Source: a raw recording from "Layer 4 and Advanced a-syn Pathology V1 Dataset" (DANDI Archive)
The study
Alpha-synuclein preformed fibrils, which seed Lewy-like aggregates, were injected into mouse primary visual cortex (V1). Neuronal calcium was then imaged in vivo, in layer 4 at 3-6 months after injection and, in a different mouse line, at an advanced stage of pathology.

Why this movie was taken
It is one of many recordings made to follow V1 activity over time after injection. It shows live Scnn1a-Cre:GCaMP8s mouse 1461 at 3 months; the file does not say whether this mouse received fibrils or was a control. GCaMP8s, targeted mainly to layer 4 excitatory neurons, brightens when they fire; it does not label aggregates. The run is labelled DG, read as drifting gratings; stimulus times are not stored. Left: two-photon fluorescence. Right: same field, dF/F against each pixel's 30th percentile in this clip, 0% (black) to +50% (white), with dim pixels damped; fine speckle is noise and embossed edges are tissue motion. The clip has 150 frames over 0-59.6 s, each averaging 4 raw frames taken at 10 Hz (0.4 s per frame), so faster events are blurred. It is an excerpt (raw frames 756-1355 of 1500), rigidly aligned, smoothed and downsized. Scale is not recorded; the view may be rotated or mirrored. Clip time zero is not stimulus onset.

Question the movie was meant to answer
Which cells or regions in this V1 field, if any, change in calcium signal during the visual stimulation run, when, and how are any changes distributed in space and time?

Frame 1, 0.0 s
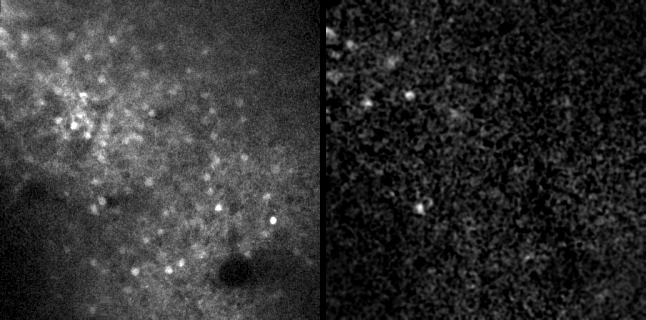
These are mainly layer 4 excitatory neurons of mouse visual cortex, the chief cortical targets of visual thalamic input, which they pass on largely to layer 2/3. When such a cell fires, calcium enters through voltage-gated channels and binds GCaMP8s, so its soma brightens and then fades as calcium is cleared. In mouse V1, many neurons prefer particular grating orientations or directions, so each stimulus normally recruits a scattered subset. The run asks which cells respond and when; across the study, such recordings test whether synuclein pathology alters that activity. Aggregates are not visible here, and this mouse's treatment is unknown.

At clip start the population is mostly quiet. Labelled somata are densest in a band running from one corner of the field toward a round, unlabelled gap, probably a blood vessel, yet only a handful exceed their own baseline: several in the dense cluster and nearby corner, and one or two neighbouring cells just beyond it. The very bright somata near the vessel show almost no dF/F, so their brightness probably reflects strong expression or steadily raised calcium rather than a current transient. The close-up territory is nearly silent, with one faint, uncertain spot. Without stimulus times, this activity could be evoked or spontaneous.

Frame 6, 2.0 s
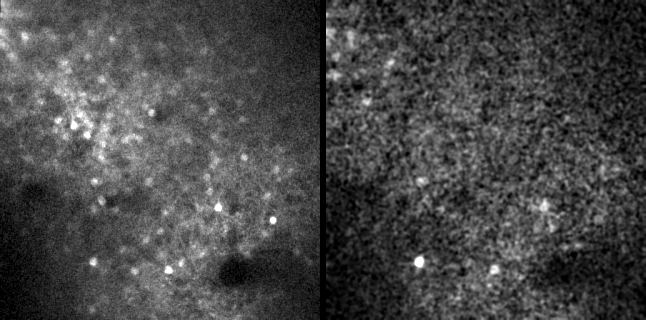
Activity passes from one sparse set of layer 4 neurons to another. The active cell beyond the dense cluster has lost about half its signal by 1.6 s and most of it by 2.0 s, and one in the cluster fades within about 0.8 s, as expected once firing stops and calcium is cleared. One bright soma toward the vessel rises by 0.4 s, peaks at 0.8 s, nearly subsides, then rises again at 2.0 s, probably two bouts of firing. A neuron on the far side of the bright somata from the vessel brightens briefly at 1.2-1.6 s. At 2.0 s a previously dim outlying neuron brightens sharply, consistent with a fresh burst.

At least three of the bright somata near the vessel show rises, so strong expression may set their baseline, but they are active too.

The tissue between somata also brightens broadly at 2.0 s, by about 8%, while the somata stay aligned and as well defined as before. Calcium in labelled dendrites and axons, perhaps from shared input, is therefore more likely than a focus shift, though a change in illumination would look similar. Whether a grating triggered this is unknown.

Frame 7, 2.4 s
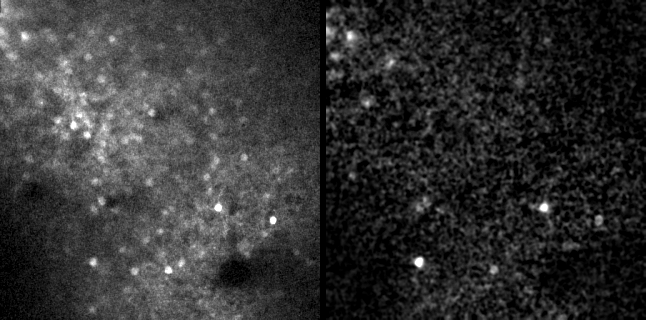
A few layer 4 neurons keep firing, or still hold calcium from recent firing, while the broad brightening around them disappears. The outlying neuron that flared at 2.0 s stays near its peak, so its calcium has not yet been cleared. One bright soma toward the vessel strengthens from a smeared, partial signal to a compact, strong one, and a soma in the corner beyond the dense cluster also brightens, probably from new spikes. The bright soma whose second rise began at 2.0 s is already declining.

The tissue between somata falls back within a single 0.4 s frame, while the somata keep their position and sharpness. Summed dendritic and axonal calcium could fall this fast with GCaMP8s, so a brief shared input remains plausible; nothing here points to tissue movement, but a brightness change of the whole image is not excluded. A soma below the dense cluster vanishes with the haze, so its burst, if real, was very short. What remains is sparse, scattered activity, with no sign of a spreading wave.

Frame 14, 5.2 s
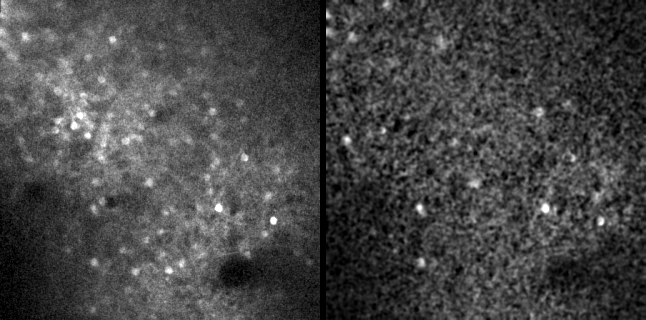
Different layer 4 neurons are now active on different schedules, so the population is not firing as one unit. The bright soma toward the vessel that strengthened at 2.4 s stays high throughout. GCaMP8s normally decays well within this span, so repeated spiking probably keeps its calcium raised. Its bright neighbour on the far side stays faint until 3.2 s, is clearly up by 4.0 s, stays strong to 4.8 s and then weakens. A third bright soma brightens only briefly around 4.0 s.

Meanwhile the outlying neuron has lost more than half its signal by 3.2 s, as calcium is cleared after its burst, and the corner cell stays up to 4.4 s and then subsides. The cell beyond the dense cluster that was active at clip start climbs again, from 2.4 s to a plateau at 4.0-5.2 s, a second and longer bout. A mid-field neuron flares at 4.8 s and partly fades at 5.2 s.

Several fainter somata appear at 5.2 s, but the tissue brightens broadly and cells shift slightly, so some may be motion rather than firing.

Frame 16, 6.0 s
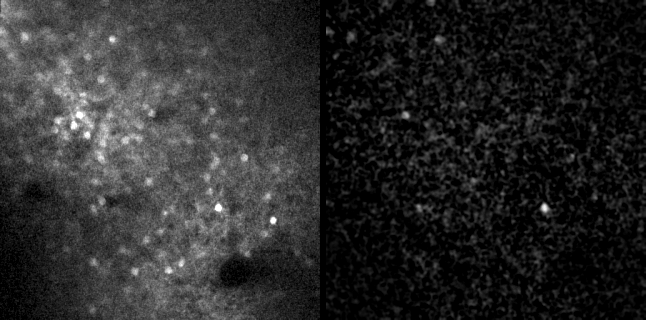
The layer 4 population settles back toward quiet, with one neuron clearly dominant. The bright soma toward the vessel still holds strong dF/F at 6.0 s, having stayed up since about 2.4 s, which probably takes continued spiking. Its bright far-side neighbour drops sharply at 5.6 s and is nearly at baseline by 6.0 s, yet stays bright in raw fluorescence, so that brightness is mostly its baseline, probably high indicator expression.

Weaker signals persist in the cell beyond the dense cluster, the corner cell and a soma along the same edge, consistent with incomplete calcium clearance, while one in the dense cluster keeps rising to 6.0 s. The far-side neuron that was briefly active at 1.2-1.6 s is up again at 5.2-6.0 s, and a cell next to it, farther out, brightens only at 5.6 s, probably in a brief burst.

The tissue between the somata darkens over the same 0.8 s, more gradually than the earlier one-frame drop. Waning input to dendrites and axons could explain this, but tissue settling remains possible, so the faintest somata are still doubtful as responders.

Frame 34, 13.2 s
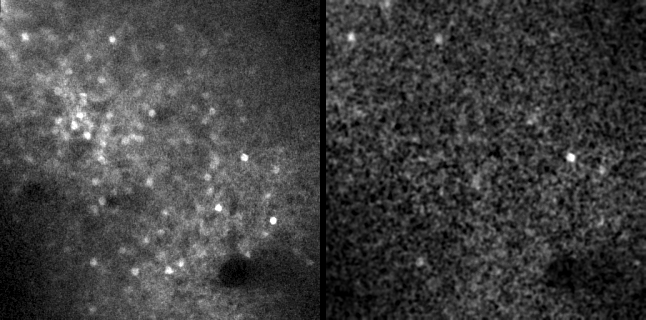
After a deep field-wide lull, activity passes from the long-active neuron near the vessel to other scattered layer 4 cells. The tissue signal falls at 6.4-8.0 s, reaching about 11% below its usual baseline at 7.6 s. Somata and surroundings dim almost in proportion, so a drop in illumination or collected light may contribute. The neurons are not all silent: the long-active soma still stands above its surroundings, recovers some signal at 8.4 s and is gone by 9.6 s, and a dense-cluster soma is active to 7.2 s but not at 8.4 s.

The corner neuron builds from 9.6 s, is strong at 10.4-12.0 s, then weakens, probably reflecting prolonged spiking. The far-side neuron, already active near 1.6 and 5.6 s, is strong at 9.2-9.6 s, fades by 12.0 s and flares strongly at 13.2 s. The field brightens broadly near 5.2, 9.2 and 13.2 s too. These intervals of about 4 s hint at a repeating drive, possibly the grating cycle, although the corner and vessel neurons do not follow it.

Somata remain crisp and in place at 13.2 s, making shared dendritic and axonal activity plausible, though illumination could also change. The dark vessel is weak evidence, because dF/F is damped in dim pixels.

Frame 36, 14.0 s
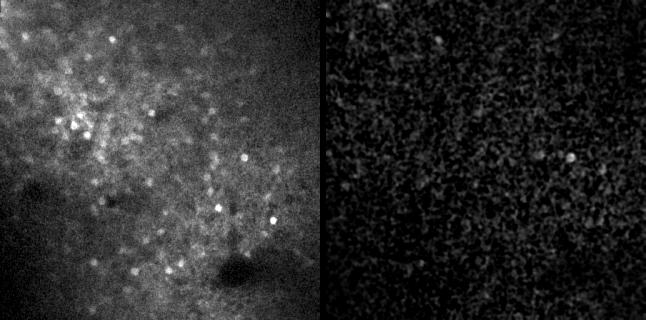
The far-side neuron's latest burst is ending. Its soma stays at or near the top of the dF/F scale through 13.6 s and is clearly weaker, though still active, at 14.0 s, consistent with spiking slowing or stopping while calcium is cleared. The corner neuron loses more than half its remaining signal by 14.0 s, so its prolonged bout is waning. A neighbouring soma farther along that edge holds a modest signal across all three frames, perhaps residual calcium or low-rate firing.

The tissue between somata darkens in two steps over 0.8 s, while the far-side soma is still bright at 13.6 s. The labelled somata stay in register and equally sharp, so a waning shared drive to dendrites and axons is a reasonable explanation and a focus shift is not evident; a change in illumination cannot be excluded. A faint soma appearing beside the far-side neuron at 14.0 s is too weak to call a responder.

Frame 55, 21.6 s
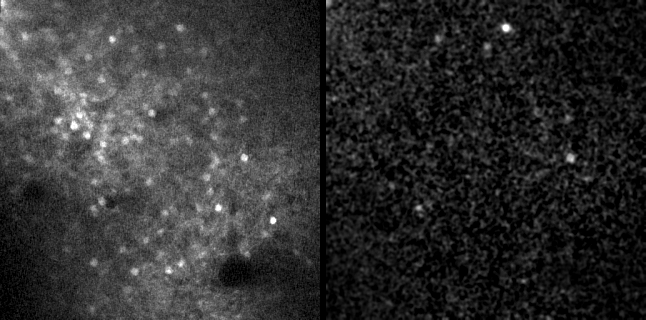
After a lull, layer 4 activity resumes in a new scattered set of neurons, each on its own schedule. The far-side neuron's burst is over by 15.2 s, when almost no cell exceeds baseline. The tissue brightens broadly at 16.4-17.2 s; partial rims on somata near the vessel at 16.4 s suggest a slight movement, but the somata stay sharp and the haze lasts over a second. The far-side neuron is weakly up at 17.2-17.6 s, and a neighbour farther out bursts at 17.6 s, clearing by 18.4 s.

The cell beyond the dense cluster that was active at clip start is active again by 19.2 s, as is the outlying neuron of 2.0 s; by 21.6 s the latter is lost while the former weakens. A cluster cell on the side facing the vessel is strong at 20.0-20.4 s and weak by 21.2 s, when a second outlying neuron, on the opposite side of the cluster and along the field edge that meets the labelled corner, begins a rise to the top of the scale at 21.6 s.

The far-side neuron fires again at 20.8-21.6 s. Its bouts near 1.6, 5.6, 9.4, 13.6, 17.4 and 21.4 s recur about every 4 s, so a repeating stimulus cycle is more likely to pace it than random spontaneous firing. No wave links the cells.

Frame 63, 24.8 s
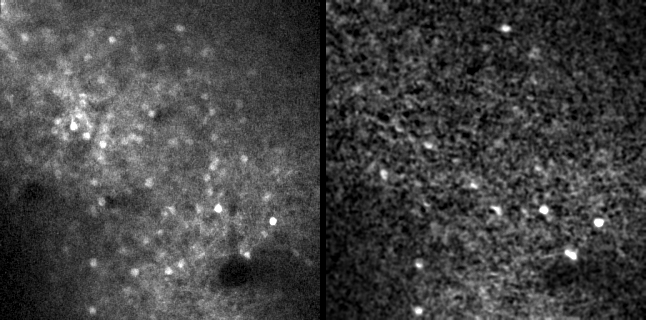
Layer 4 now recruits a more concentrated group of neurons around the vessel, their onsets overlapping rather than scattered. The far-side neuron's bout ends, with only a modest signal left at 22.8 s. A neuron at the vessel's edge brightens then, is strong by 23.2 s and stays high. Thin processes brighten with its soma, probably dendrites into which calcium enters during spiking, though a focus shift could also bring this cell into view.

The two very bright somata nearby rise together from 22.8 s, reach the top of the scale by 23.6 s and stay high to 24.8 s; several smaller somata between them and the dense cluster join at 23.6-24.4 s. Shared visual drive or local excitation could explain this grouping. The second outlying neuron and one at the field's edge also stay active, so activity is not confined to the vessel region.

The tissue between somata brightens progressively from 22.8 s, consistent with rising input, but frames at 24.0 and 24.8 s are slightly displaced, with embossed edges in the dense cluster, leaving the newest faint spots doubtful.

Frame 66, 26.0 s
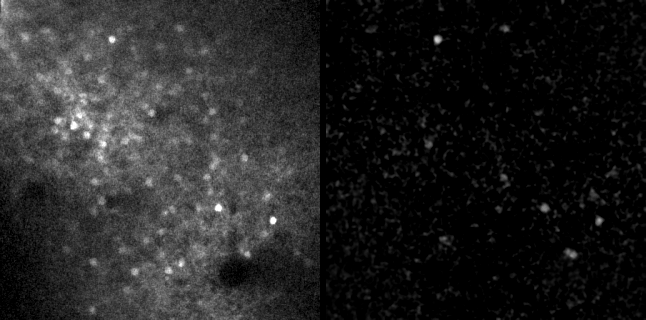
The overlapping activity around the vessel is winding down while another layer 4 neuron fires elsewhere. The vessel-edge cell weakens sharply by 25.2 s and its thin process disappears, whereas the two very bright somata stay strong then and dim mainly by 25.6 s. All three retain modest dF/F at 26.0 s, consistent with reduced spiking and incomplete calcium clearance. The second outlying neuron also fades, and the field-edge cell is faint by 25.6 s. Against this decline, a neuron between that outlying cell and the labelled corner brightens from 25.2 to 26.0 s, probably in a new burst. A mid-field soma flares only at 25.6 s.

Several irregular spots from 24.8 s vanish with the embossed edges, so they were probably motion. The broad tissue signal, however, peaks at 25.2 s, after most of those spots have gone, and then collapses by 26.0 s. Waning shared drive to dendrites and axons could explain this, but so could an illumination change; this field-wide drop may also exaggerate the somatic fading.

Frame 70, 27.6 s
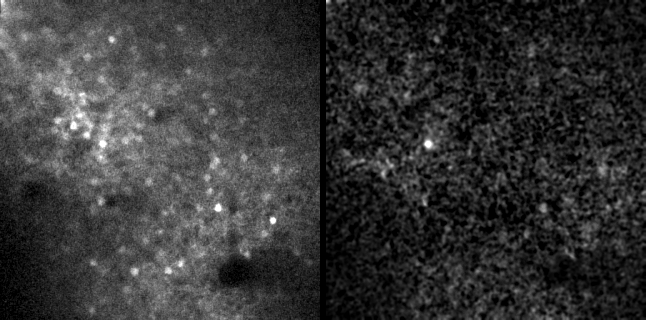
A neuron at the vessel-facing edge of the dense cluster takes over as the most active layer 4 cell while the previous group falls quiet. This soma, already active at 20.0-20.8 s, rises from 26.0 s to a strong signal by 26.8 s, dips at 27.2 s and is strong again at 27.6 s, probably from two closely spaced bouts of spiking, though movement or the brighter surroundings could also cause the dip. The neuron between the second outlying cell and the labelled corner fades unevenly. Of the vessel group, one very bright soma is lost by 26.8 s, while the other still holds signal at 27.6 s and the vessel-edge cell weakens after 27.2 s.

The tissue brightens first around the dense cluster, by about 10% of its own level between 26.0 and 27.2 s against 5% nearer the vessel; the vessel side catches up by 27.6 s. Because each region is compared with itself, denser labelling does not explain the lead, so local drive to dendrites and axons could begin there. It is one short event, and streaks along the cluster's edge at 27.6 s suggest movement, so it is not clear evidence of a spreading wave.

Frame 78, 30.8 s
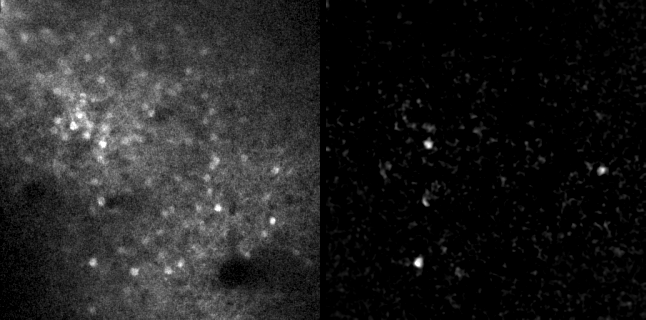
A few layer 4 neurons keep firing while the broad tissue signal around them collapses. The vessel-facing cell of the dense cluster stays near the top of the dF/F scale through 29.6 s, weakens briefly around 30.4 s and is strong again at 30.8 s, so it has probably spiked repeatedly for about 4 s. A neuron beyond the two very bright somata, away from the vessel, is strongly active by 28.4 s and still bright at 30.4 s, then begins to fade. A third, the outlying neuron of 2.0 s, which lies at the far end of the row of somata leading away from the vessel, rises at 30.0-30.4 s and strengthens at 30.8 s, a fresh burst that the falling background cannot explain.

A small soma beside one very bright cell peaks at 29.6 s and is nearly gone by 30.4 s, but paired bright and dark edges there show movement, so its burst is uncertain. This is the clip's clearest movement: the haze peaks at 28.8 s and somata are most blurred at 29.2 s, losing about 15% of their fine contrast, then sharpen as it disappears. A focus shift therefore contributes, although reduced input to dendrites and axons may add to the fall.

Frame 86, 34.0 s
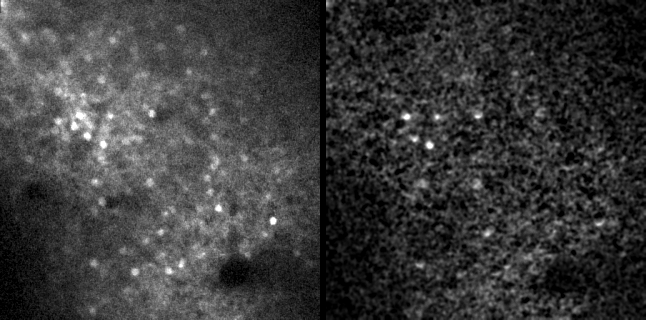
Layer 4 activity moves between small groups of neurons while one cell keeps firing. The vessel-facing neuron of the dense cluster is strong in every frame from 30.8 to 34.0 s, so sustained spiking, rather than leftover calcium, probably keeps it raised. The outlying neuron at the far end of the row fades from 31.2 s and is faint by 32.8 s, as calcium is cleared. Two somata at the row's vessel end brighten by 32.0 s, then the one between them and the far end peaks around 32.4-32.8 s; all are weak by 33.6 s. This order, far end, vessel end, then middle, does not fit a wave travelling along the row.

A cluster soma rises at 33.6 s, and several in and just beyond the cluster join it at 34.0 s. Shared input could recruit them together, and the field-wide tissue rise at 34.0 s, with somata still crisp, is compatible with that. The frame is displaced slightly, so partial rims elsewhere and the fainter new cells remain doubtful.

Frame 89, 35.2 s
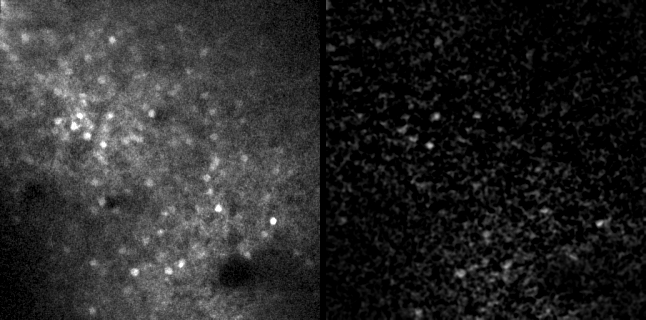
The group of layer 4 neurons recruited in and beside the dense cluster is falling silent cell by cell, not all at once. The cluster soma that rose first, at 33.6 s, weakens by 34.4 s and is much reduced by 34.8 s, while its neighbour peaks at 34.4 s and then declines. The vessel-facing neuron and the cell just beyond the cluster fade more slowly, still holding signal at 35.2 s, probably through residual calcium or a few late spikes. Their persistence as the tissue signal collapses supports genuine firing in this core group, whereas the two faint somata below the cluster at 34.0 s remain doubtful.

The tissue brightening peaks at 34.4 s, with a bright rim along the vessel and a dark patch beside the outer active soma indicating movement, and is nearly gone by 35.2 s. Waning shared input may contribute. One very bright soma shows a partial, crescent-like signal at 34.8-35.2 s, when the frames are slightly displaced, so new firing there is uncertain. The soma in the middle of the row and the row member nearest the vessel rise modestly by 35.2 s, probably from new spikes.

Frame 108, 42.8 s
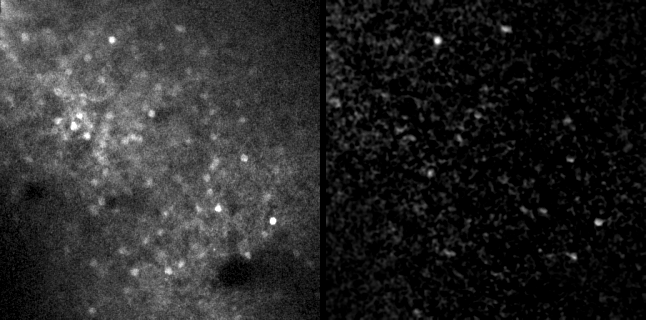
Layer 4 activity returns to the vessel region, then gives way to a few scattered neurons. The vessel-facing cluster cell has largely faded by 36.4 s, when one very bright soma, the vessel-edge cell with its thin processes, and the nearby row of somata are active together. Most have faded by 37.6 s, while a cluster soma and the far-side neuron flare at 36.8-38.0 s. By 38.4 s the other very bright soma is at the top of the scale, where it stays to 40.0 s, and at 39.2 s the vessel-edge cell and its processes brighten again beside it. This change of partners is hard to explain by one repeated focus shift, so it supports separate bouts of spiking with calcium entering dendrites. However, haze accompanies both appearances, and a crescent at the cell's edge at 37.6 s shows some movement.

The neuron between the second outlying cell and the labelled corner is strong at 38.4-40.4 s, weakens by 41.6 s and recovers at 42.8 s, probably from renewed firing. The far-side neuron and the same cluster soma brighten together again at 41.2-41.6 s, about 4 s after their previous bouts, and then fade. This shared spacing matches the far-side neuron's earlier rhythm and suggests a common, probably stimulus-paced, drive. By 42.8 s the tissue near the vessel is dark, and partial somatic signals there are doubtful.

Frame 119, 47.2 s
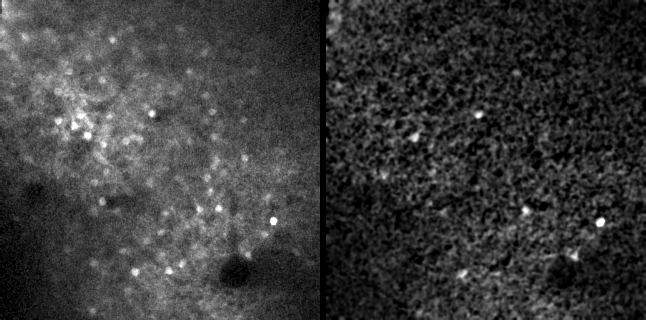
Layer 4 activity resumes after a field-wide lull at 43.6 s, with brief bursts in some neurons and prolonged signals in others. The neuron between the second outlying cell and the labelled corner fades and is faint by 46.4 s. One very bright soma near the vessel strengthens by 44.8 s and stays high to 47.2 s, even as the surrounding tissue dims at 45.6 s, so repeated spiking probably sustains it. The far-side neuron flares at 45.6 s, about 4 s after its last bout, and is weak by 46.4 s; a cluster soma that shared its two previous bouts is modestly up again. The neuron just beyond the dense cluster builds from 44.8 s and is strong at 46.0-47.2 s.

The vessel-edge cell, its thin process and the row's middle soma brighten at 44.4 s, wane, then partly return at 47.2 s. Shared input could recruit them repeatedly, but a ring-like rim elsewhere at 44.4 s and displaced frames then and at 47.2 s show some tissue movement. A compact soma near the other very bright cell and one in the dense cluster also brighten at 46.8-47.2 s, probably from new spikes.

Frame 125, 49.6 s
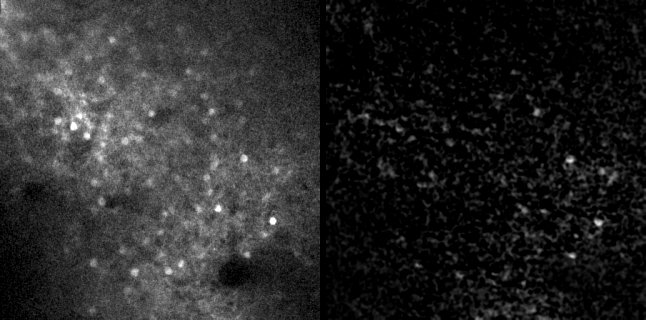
A brief grouping of layer 4 activity in and beside the dense cluster breaks up, and the population becomes mostly quiet. At 47.6 s the cluster soma that brightened at 46.8-47.2 s is still strong, joined by other cluster somata and one below them, while the vessel-facing neuron stays near baseline. Most fade by 48.0-48.4 s as calcium clears, but the cell below becomes most compact and bright at 48.4 s and is weak by 49.2 s, a longer signal consistent with several spikes. The neuron just beyond the cluster is fading from its peak.

Near the vessel, the sustained very bright soma weakens after 48.0 s, while the vessel-edge cell peaks at 48.0-48.4 s, so their spiking is probably not locked together. A neighbour of the far-side neuron brightens irregularly at 48.8 s, in a displaced frame, so it is uncertain. At 49.6 s the far-side neuron itself brightens compactly, together with the cell farther out; it comes about 4 s after its 45.6 s burst.

The tissue signal collapses by 49.6 s, with somata still recognisable in place, so reduced input is plausible but an illumination change is not excluded. Elongated mid-field spots at 48.0 s do not persist and were probably motion.

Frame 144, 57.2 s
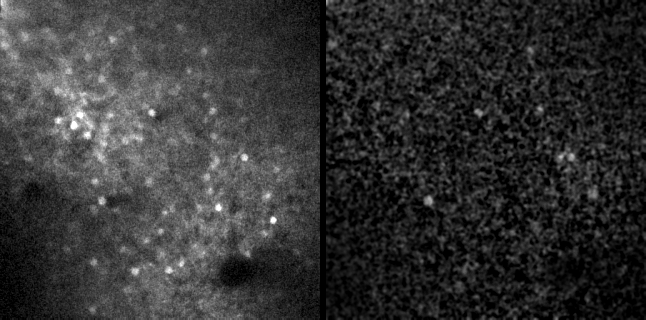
After a deep lull at 50.0-52.0 s, when the field falls about 10% below baseline and almost no soma stands above its surroundings, layer 4 activity resumes in a few cells. The far-side neuron rises at 52.8-53.2 s. A neuron well below the dense cluster, beside the one active at clip start, is already up at 53.2 s and peaks at 54.0 s, then fades. The haze and embossed edges at 53.6-54.0 s show movement, so most other spots then are doubtful.

The neuron just beyond the dense cluster is a persistent responder. It keeps a weak signal at 54.8 s, when almost the whole field is dark again, climbs to a clear peak at 56.4 s and is still active at 57.2 s. Intermittent spiking could sustain this, because the movement cannot explain a signal that outlasts it.

At 56.0-56.4 s the vessel-edge cell, its thin process and two row somata, the middle one and its neighbour toward the vessel, brighten together while the upper field stays dim. Shared input could recruit them, though a recurring focus shift could also bring them into view. All are lost by 57.2 s, when the neuron well below the cluster is active again and the far-side neuron, on its roughly 4-s rhythm, and its immediate neighbour rise, probably in new bursts.

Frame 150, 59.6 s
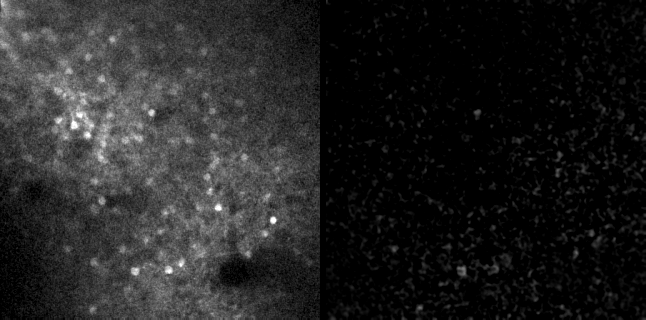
Layer 4 activity collapses to near silence, then faintly restarts as the clip ends. The far-side neuron peaks at 57.6 s, when its neighbour and the cell well below the cluster have faded, so their bursts end separately. By 58.0 s the far-side cell is weak too, as calcium clears. The tissue signal also falls abruptly between 57.6 and 58.0 s. Waning input to dendrites and axons could contribute; the somata stay sharp and in place, so a focus shift is not evident, but an illumination change is possible.

At 59.2 s almost only the cell well below the cluster exceeds baseline. By 59.6 s it is lost, while the persistent cell just beyond the cluster and the row's middle soma rise modestly, probably from a few new spikes, and faint haze returns toward the vessel.

Across the clip, layer 4 activity is sparse and recurrent, sometimes grouped, with no clear wave. The field-wide signal and the far-side neuron both recur about every 4 s, so a regular stimulus cycle probably paces part of this activity. Without stimulus times no response can be assigned to a particular grating, and any synuclein effect remains unresolved.

